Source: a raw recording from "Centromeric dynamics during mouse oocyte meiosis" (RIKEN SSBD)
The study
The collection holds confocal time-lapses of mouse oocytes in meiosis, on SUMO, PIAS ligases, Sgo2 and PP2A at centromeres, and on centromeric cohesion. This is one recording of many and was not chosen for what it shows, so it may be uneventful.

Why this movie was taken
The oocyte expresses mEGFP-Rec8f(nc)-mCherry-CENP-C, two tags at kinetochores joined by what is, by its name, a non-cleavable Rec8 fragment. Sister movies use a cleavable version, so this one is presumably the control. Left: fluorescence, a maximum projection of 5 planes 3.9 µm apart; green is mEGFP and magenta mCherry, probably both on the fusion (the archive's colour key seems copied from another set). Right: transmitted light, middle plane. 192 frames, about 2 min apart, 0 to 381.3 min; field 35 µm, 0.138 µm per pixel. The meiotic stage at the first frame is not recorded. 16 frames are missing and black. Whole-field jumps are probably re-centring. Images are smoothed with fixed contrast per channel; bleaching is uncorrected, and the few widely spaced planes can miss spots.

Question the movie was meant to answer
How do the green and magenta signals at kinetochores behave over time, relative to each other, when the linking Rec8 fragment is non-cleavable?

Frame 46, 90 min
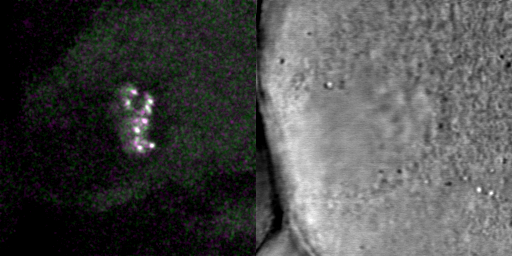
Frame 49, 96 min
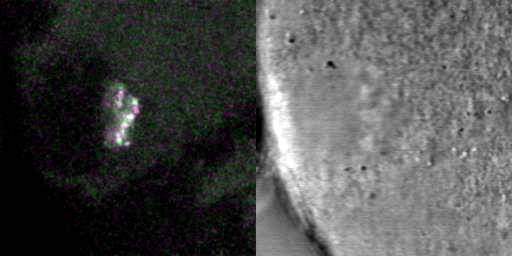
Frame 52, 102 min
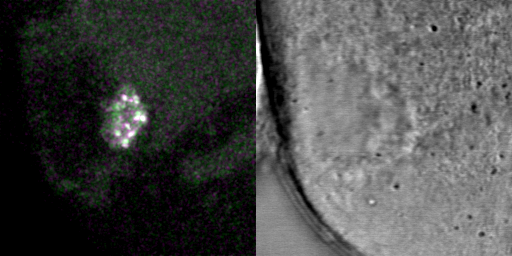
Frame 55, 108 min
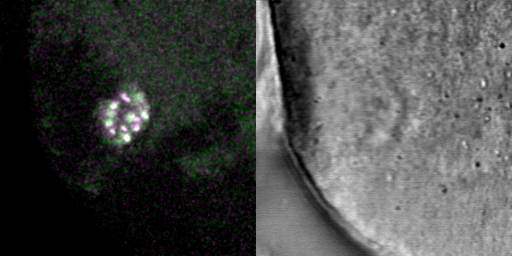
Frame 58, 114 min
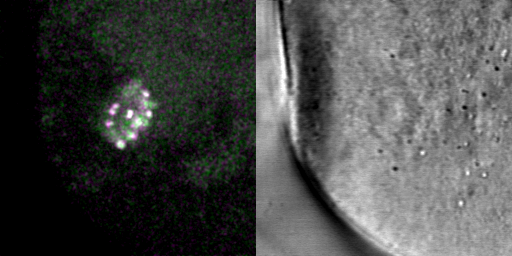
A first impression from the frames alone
The CENP-C fusion loads onto kinetochores and chromatin between the divisions, then is shed. Seen: the group signal roughly doubles from about 90 to 108 min in both tags, with haze between the sharp kinetochores. It declines slowly from about 142 min and steeply from 154 to 174 min, while the cytoplasm does not fall in parallel. Sister oocytes, cleavable or not, are noted to behave similarly, so this is not a linker effect. Inference: low Cdk1 activity or phosphatase activity may open CENP-C-type binding sites between the divisions, making the probe an unplanned reporter of cell-cycle state. The tighter packing of the group adds to projected brightness but should not by itself raise integrated signal twofold.

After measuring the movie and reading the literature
Centromere probe gathers on egg chromosomes between divisions
Between the two meiotic divisions of a mouse egg, an added fluorescent CENP-C probe builds up about 1.6 to 3.6-fold on the chromosomes and then drops off, in all four eggs with the uncleavable linker but with almost no net build-up in either of two eggs with the cleavable one.

Limits first. Nothing here reports Cdk1, DNA or endogenous CENP-C, and the raw planes were not available, so the cause, and whether natural CENP-C does this, are untested.

A mouse oocyte passes from meiosis I to II without replicating DNA. In this control movie a tagged CENP-C fusion changes sharply in that gap. After anaphase the retained group carries about half the metaphase signal, then brightens, with haze between spots. Both tags peak near 120 min at 3.6 times the trough by an adaptive mask, 2.5 times by a fixed aperture, then fall steeply as chromosomes spread.

The rise and fall occurs in 4 of 4 non-cleavable oocytes (fixed-aperture magenta gain 1.6-2.5x), peaking 44-50 min after anaphase and half gone by 64-88 min. Projection alone is unlikely to produce it: simulated foci change the projected sum by about 15% at most on average, although single frames of a flat group can vary by a third. The earliest brightening, frames 41-46, coincides with stage jumps, and should not be trusted; the doubling in frames 47-61 does not. Saturation hides part of the peak.

What went against the first reader: in the main movie the mean signal at the spots shows no trend (rho 0.07) while the total and area grow. Loading onto kinetochores is therefore not shown there; accumulation on the chromosome group is. Also, 0 of 2 cleavable oocytes show a comparable net rise, so linker or fate of the cleaved piece matters. Two oocytes cannot say which.

The cleavable oocytes do add something. Separase strips green at anaphase; green then climbs back at the magenta spots in 2 of 2 (0.122 to 0.245, rho 0.91; 0.104 to 0.225, rho 0.95) while magenta stays flat or falls slightly. Packing or focus would move both colours. Intact probe thus appears to load or exchange between divisions, though the whole-group amount depends on aperture.

Low Cdk1 activity is a reasonable guess. CENP-C is mobile in interphase and immobile in mitosis in chicken cells, but there Cdk1 favours CENP-A binding, so broader chromatin binding may fit the haze better. Fly oocytes exchange CENP-C in prophase I. I found no report of a gain between the mammalian divisions, but the likely source paper could not be read.

The deciding test is endogenous CENP-C, and mCherry-CENP-C without Rec8, imaged in dense stacks through the same 90 min.

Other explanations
A. Projection or packing, 0.05: simulated change for 20 point foci is under about 15% (loose to flat-tight: 431 to 485 at axial FWHM 4 µm, 333 to 380 at 2.5 µm), though single frames vary by up to about a third when the group is flat. The simulation treats points, not haze.
B. Focus, depth or re-centring, 0.05 alone: could shape frames 41-46 in main; not the later rise nor the common timing in 4 oocytes.
C. Rec8 fragment, not CENP-C, drives part of the binding, 0.3: fits 4 of 4 against 0 of 2; against, magenta haze rises also in both cleavable oocytes (0.02-0.05 to 0.14-0.15).
D. Cleaved Rec8-CENP-C piece is unstable or blocks sites, hiding a rise in cleavable oocytes, 0.35 for the construct difference: untested; no direct paper found.
E. Partial nuclear compartment or import, 0.1: round hazy mass in main frames 55-78, no visible envelope, no marker.
F. New synthesis plus ordinary binding, 0.05 alone: cannot explain the steep loss. Bleaching could add to the later low level but not to a rise.
G. Overexpression artefact of the probe (no change in endogenous CENP-C), 0.4, not exclusive of (1): untested.

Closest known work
Nearest, PMC8942963 (opened, passages): DT40 FRAP, CENP-C mobile in interphase and immobile in mitosis; same: cell-cycle-dependent exchange; differs: somatic chicken cells, no net gain between meiotic divisions. PMC10721191 (opened, passages): fly oocytes load and exchange CENP-C in prophase I; same: meiotic CENP-C exchange; differs: stage and organism. PMC3531500 (opened, passages): fly male meiosis, CENP-C present through both divisions, lost after telophase II, no CID assembly in anaphase/telophase I. PMC8629431 (opened, passages): a CENP-C DNA-binding sequence targets TEV in mouse oocytes; dynamics not described in passages read. PMC12436617 (opened, passages): cyclin B1-Cdk1 may fall only partly between divisions; cites Ding 2018. PMC9656630 (opened, passages): separase sensors; no probe loading found. PMC2652116 and PMC13679647: abstracts only. Left as new: the transient gain of a CENP-C fusion between the divisions in mouse oocytes and its dependence on the construct.

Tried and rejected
Packing as sole cause. Threshold-mask growth as sole cause: fixed aperture keeps 1.6-2.5x. Assigning the gain to kinetochores: mean spot signal in main does not rise. It rises in mut_L7 (0.345 to 0.684 G) and modestly in mut_L4 and mut_L1. Polar-body repeat: brightens in main frames 43-44 but during stage jumps, then leaves the field. The 35 px aperture is too small for metaphase groups and was not used for metaphase ratios. Late frames not used: mut_L1 (polar body followed), mut_L4 (signal lost), 160210_L8 (polar body). Metaphase baselines in mut_L1, L7 and L4 are weak: 2-4 frames only. Correction to my first version: its cleavable movie labels were wrong, its claim that re-centrings never coincide with the trend was false for frames 41-46, and 'packing changes the sum by about 10%' is now about 15%.

